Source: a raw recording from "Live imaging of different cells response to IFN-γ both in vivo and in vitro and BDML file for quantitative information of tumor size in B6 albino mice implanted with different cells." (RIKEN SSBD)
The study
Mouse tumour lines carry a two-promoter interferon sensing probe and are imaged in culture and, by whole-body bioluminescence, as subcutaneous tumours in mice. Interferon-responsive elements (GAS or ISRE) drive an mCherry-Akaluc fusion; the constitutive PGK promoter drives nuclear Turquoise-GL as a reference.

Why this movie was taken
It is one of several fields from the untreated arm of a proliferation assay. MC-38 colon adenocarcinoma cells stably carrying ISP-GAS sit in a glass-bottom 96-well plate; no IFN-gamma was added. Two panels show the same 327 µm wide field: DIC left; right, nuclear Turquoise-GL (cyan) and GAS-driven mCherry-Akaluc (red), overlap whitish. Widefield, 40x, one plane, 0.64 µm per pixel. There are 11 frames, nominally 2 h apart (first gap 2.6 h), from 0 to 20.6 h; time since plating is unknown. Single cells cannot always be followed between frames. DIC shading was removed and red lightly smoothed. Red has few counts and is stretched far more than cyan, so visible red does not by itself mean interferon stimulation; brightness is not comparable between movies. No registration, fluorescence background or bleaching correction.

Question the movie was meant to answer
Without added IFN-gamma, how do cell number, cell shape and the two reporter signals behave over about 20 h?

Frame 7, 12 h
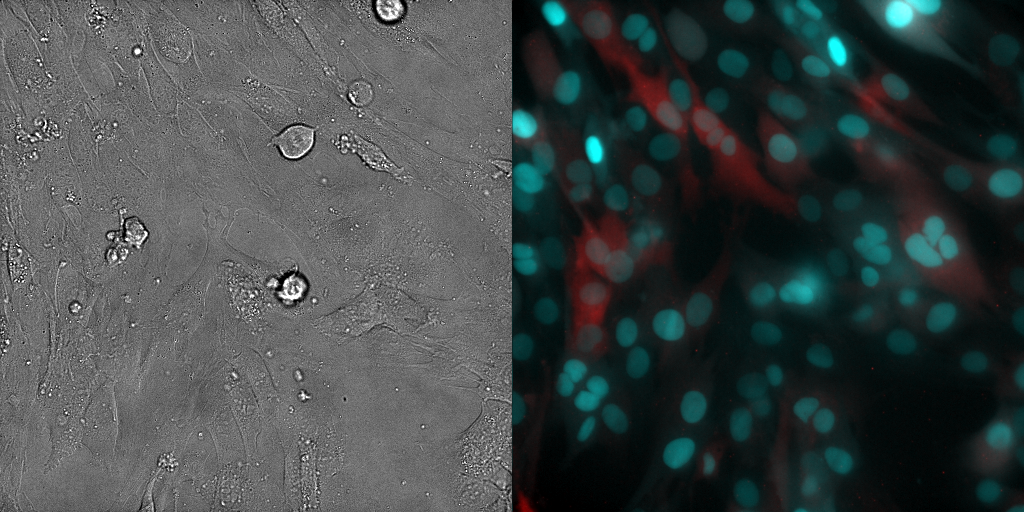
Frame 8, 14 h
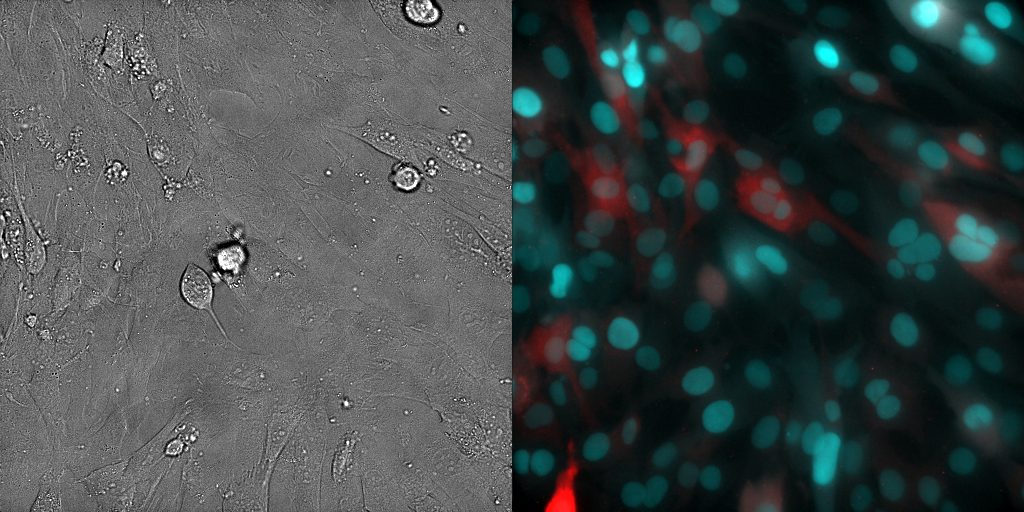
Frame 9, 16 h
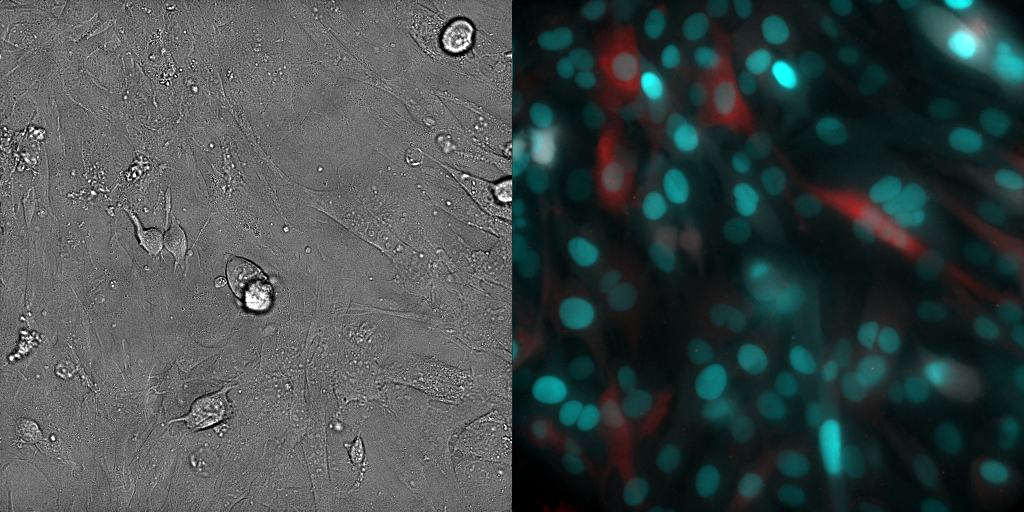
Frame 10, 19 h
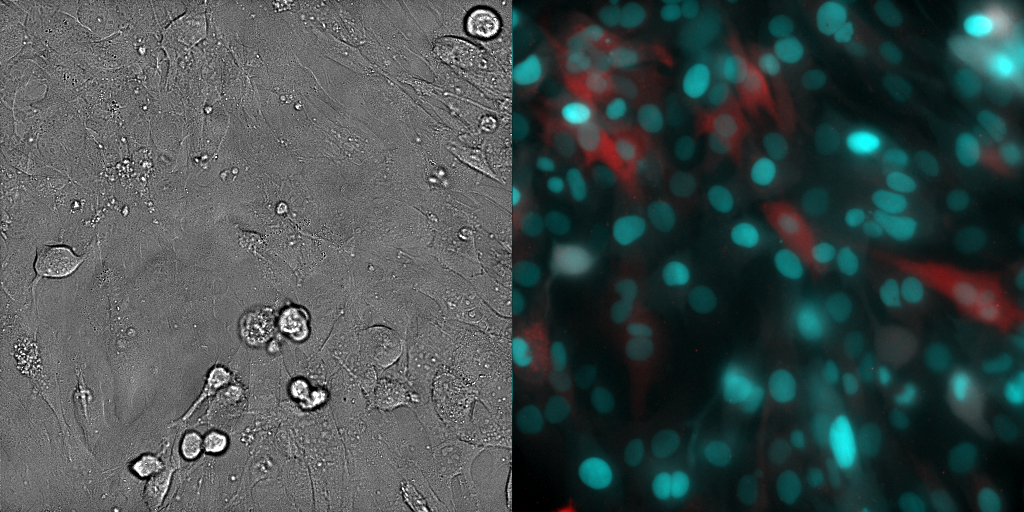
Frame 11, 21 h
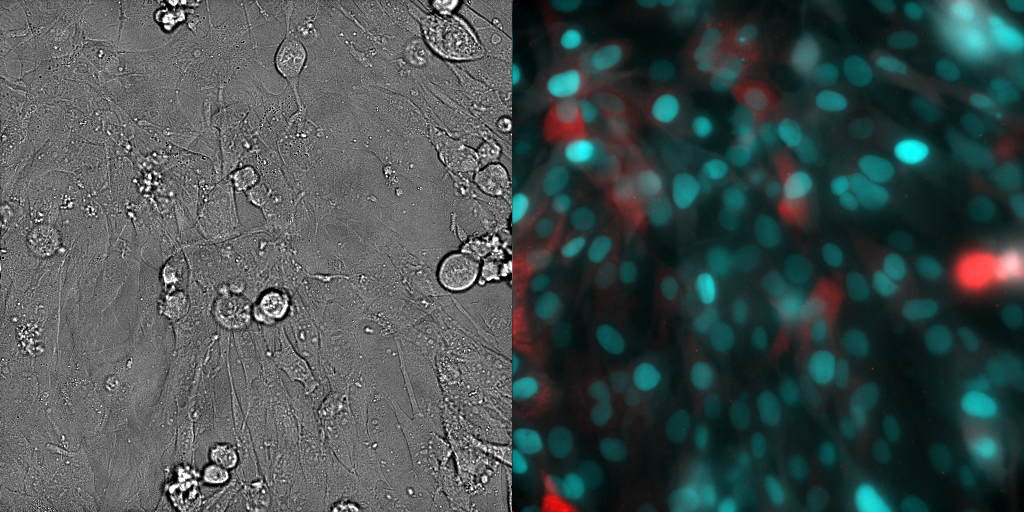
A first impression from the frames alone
A multinucleate cell makes a long directed run with its nuclei in single file. Seen: at 14 h the cell has a thin process. At 16 h its three lobes are lined up in a narrow body far along that direction, and at 19 h they are regrouped in a broad body with a tail behind. The notes estimate almost 100 µm and then about 75 µm, relative to the nuclear cluster. Inference: splitting the nucleus into small units may let a large cell pass through narrow gaps in a crowded layer, with nuclei threaded one by one. Established: the nucleus often limits passage through tight spaces. That multinucleation helps rather than merely fails to hinder is a guess.

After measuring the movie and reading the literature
Three-nucleus tumour cell travels far; nuclei sometimes line up
One mouse colon tumour cell with three nuclei moved about 150 micrometres in four hours with its nuclei in a row midway, but two other many-nucleus cells travelled 120 to 130 micrometres in the same time with their nuclei bunched, so the row is not needed for a long run.

What cannot be answered comes first. Whether several nuclei help a cell move needs multinucleate and mononucleate cells tracked in the same layer. At 2 h gaps that test fails: automatic matching gave the same distances for unrelated frames. So neither a speed advantage nor its absence is shown.

The run itself is real, for one cell. A GAS-red cell carries one large and two small nuclei, a pattern that fits no other red triplet in this movie. Frame 9 is the weak link, because its large lobe merges with another nucleus and was placed by eye. The cell moved 76 and 75 um in consecutive intervals, about 148 um net in 4 h, and had been heading the same way since frame 6. Landmark cells moved in other directions, so the field did not shift.

The single file is seen in frames 7 and 9, two of six frames. In frame 7 it follows the shortest step, 25 um. The body is narrowest in these two frames, 19 and 16 um against 25-28 um in the others. This association comes from six frames of one cell; it holds at two of three thresholds (p 0.04 and 0.005) and not at the third (0.21). Position error makes the two rows overlap frames 5 and 10, and three random points look as straight a quarter of the time. Passive lining-up in a narrow body is therefore the likelier reading, not a proven one.

Two counts speak against the proposed benefit. Of three multinucleate long runs followed by hand, only this one had a row: a trinucleate cell in s33 covered 122 um and a four-nucleus cell in s34 about 132 um in 4 h with nuclei in rosettes. And the largest lobe is as wide as a median nucleus, 15-16 against 15.3 um, so the largest unit is not reduced. No gap is visible; one-plane imaging cannot tell passing through from passing over.

Against my reading: this cell went farther than the others I followed. The bright mononucleate neighbour managed 66 um once, but only 7-31 um in its other steps, and the bright s33 mononucleate cell stepped 7-49 um. These few, hand-picked cells leave open a real difference in travel.

Persistent travel of polyploid tumour cells is published (PMC6085392), and more lobes speeding channel passage is known in neutrophils. The likely source paper used these movies to count nuclei; the passages read mention neither motility nor multinucleation. What remains new is one example of nuclei changing order during a run.

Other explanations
1. Splitting the nucleus helps threading through narrow gaps (about 5%). For: row and narrow body (15-18 um) in frame 9; largest distance followed. Against: row absent in 2 of 3 runs; largest lobe full-sized; no gap visible; in frame 9 the cell overlaps a neighbour's nuclei in projection, so it may pass over or under. Required test (speed of multinucleate against mononucleate cells at matched density) cannot be run at 2 h gaps.
2. Row unrelated to body shape, chance arrangement of three points (about 12%). For: 25% chance per frame, n = 6. Against: association with width.
3. Different GAS-red cells confused (about 5%). For: 2 h gaps, frame 9 large lobe by eye. Against: lobe pattern unique in this movie.
4. Stage shift (about 3%). Against: no common displacement of landmark cells.
Collective streaming may contribute to any of these: in s34 another four-nucleus cell drifted the same way as the runner.

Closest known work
Nearest: PMC6085392 (opened, passages): polyploid giant MDA-MB-231 cells tracked every 10 min were slower but about 35% more persistent and covered more net distance at lags of 150 min or more. Same: multinucleate/polyploid tumour cells with persistent travel. Different: human breast line, 50+ cells, no nuclear single file.
PMC10309577 (opened, passages): neutrophils with more nuclear lobes cross narrow channels faster. Same: the guessed mechanism. Different: lobes of one nucleus, leukocytes, real channels.
PMC10576317, PMC12374962 (openings only): persistent migration in daughter cells of giant cancer cells.
Left as new: only the example of three separate nuclei passing from cluster to row and back in one MC-38 cell. Searches for nuclei lining up in moving multinucleate cells and MC-38 multinucleate motility (27) returned nothing closer in titles or openings.

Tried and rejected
Population speeds by automatic matching: true frame pairs (median 29, p95 65 um) did not differ from unrelated pairs (30, 68 um), so no claim that this cell is faster or slower than average can be made. Whole-field drift by correlation: weak. Automatic recovery of the frame 9 large lobe: failed. Following into frame 11: a rounded, very bright GAS-red cell lies near the last position, possibly the same cell rounding up, but no nuclear pattern survives. GAS-red mononucleate comparators: identities ambiguous.
Artefact check: a single-plane widefield projection can make nuclei at different heights look lined up or overlapping and cannot show whether the cell went through, over or under others. Red smoothing and display stretch affect body width, hence three thresholds. Only three clear multinucleate runners were chosen by eye, which favours fast, recognisable cells.

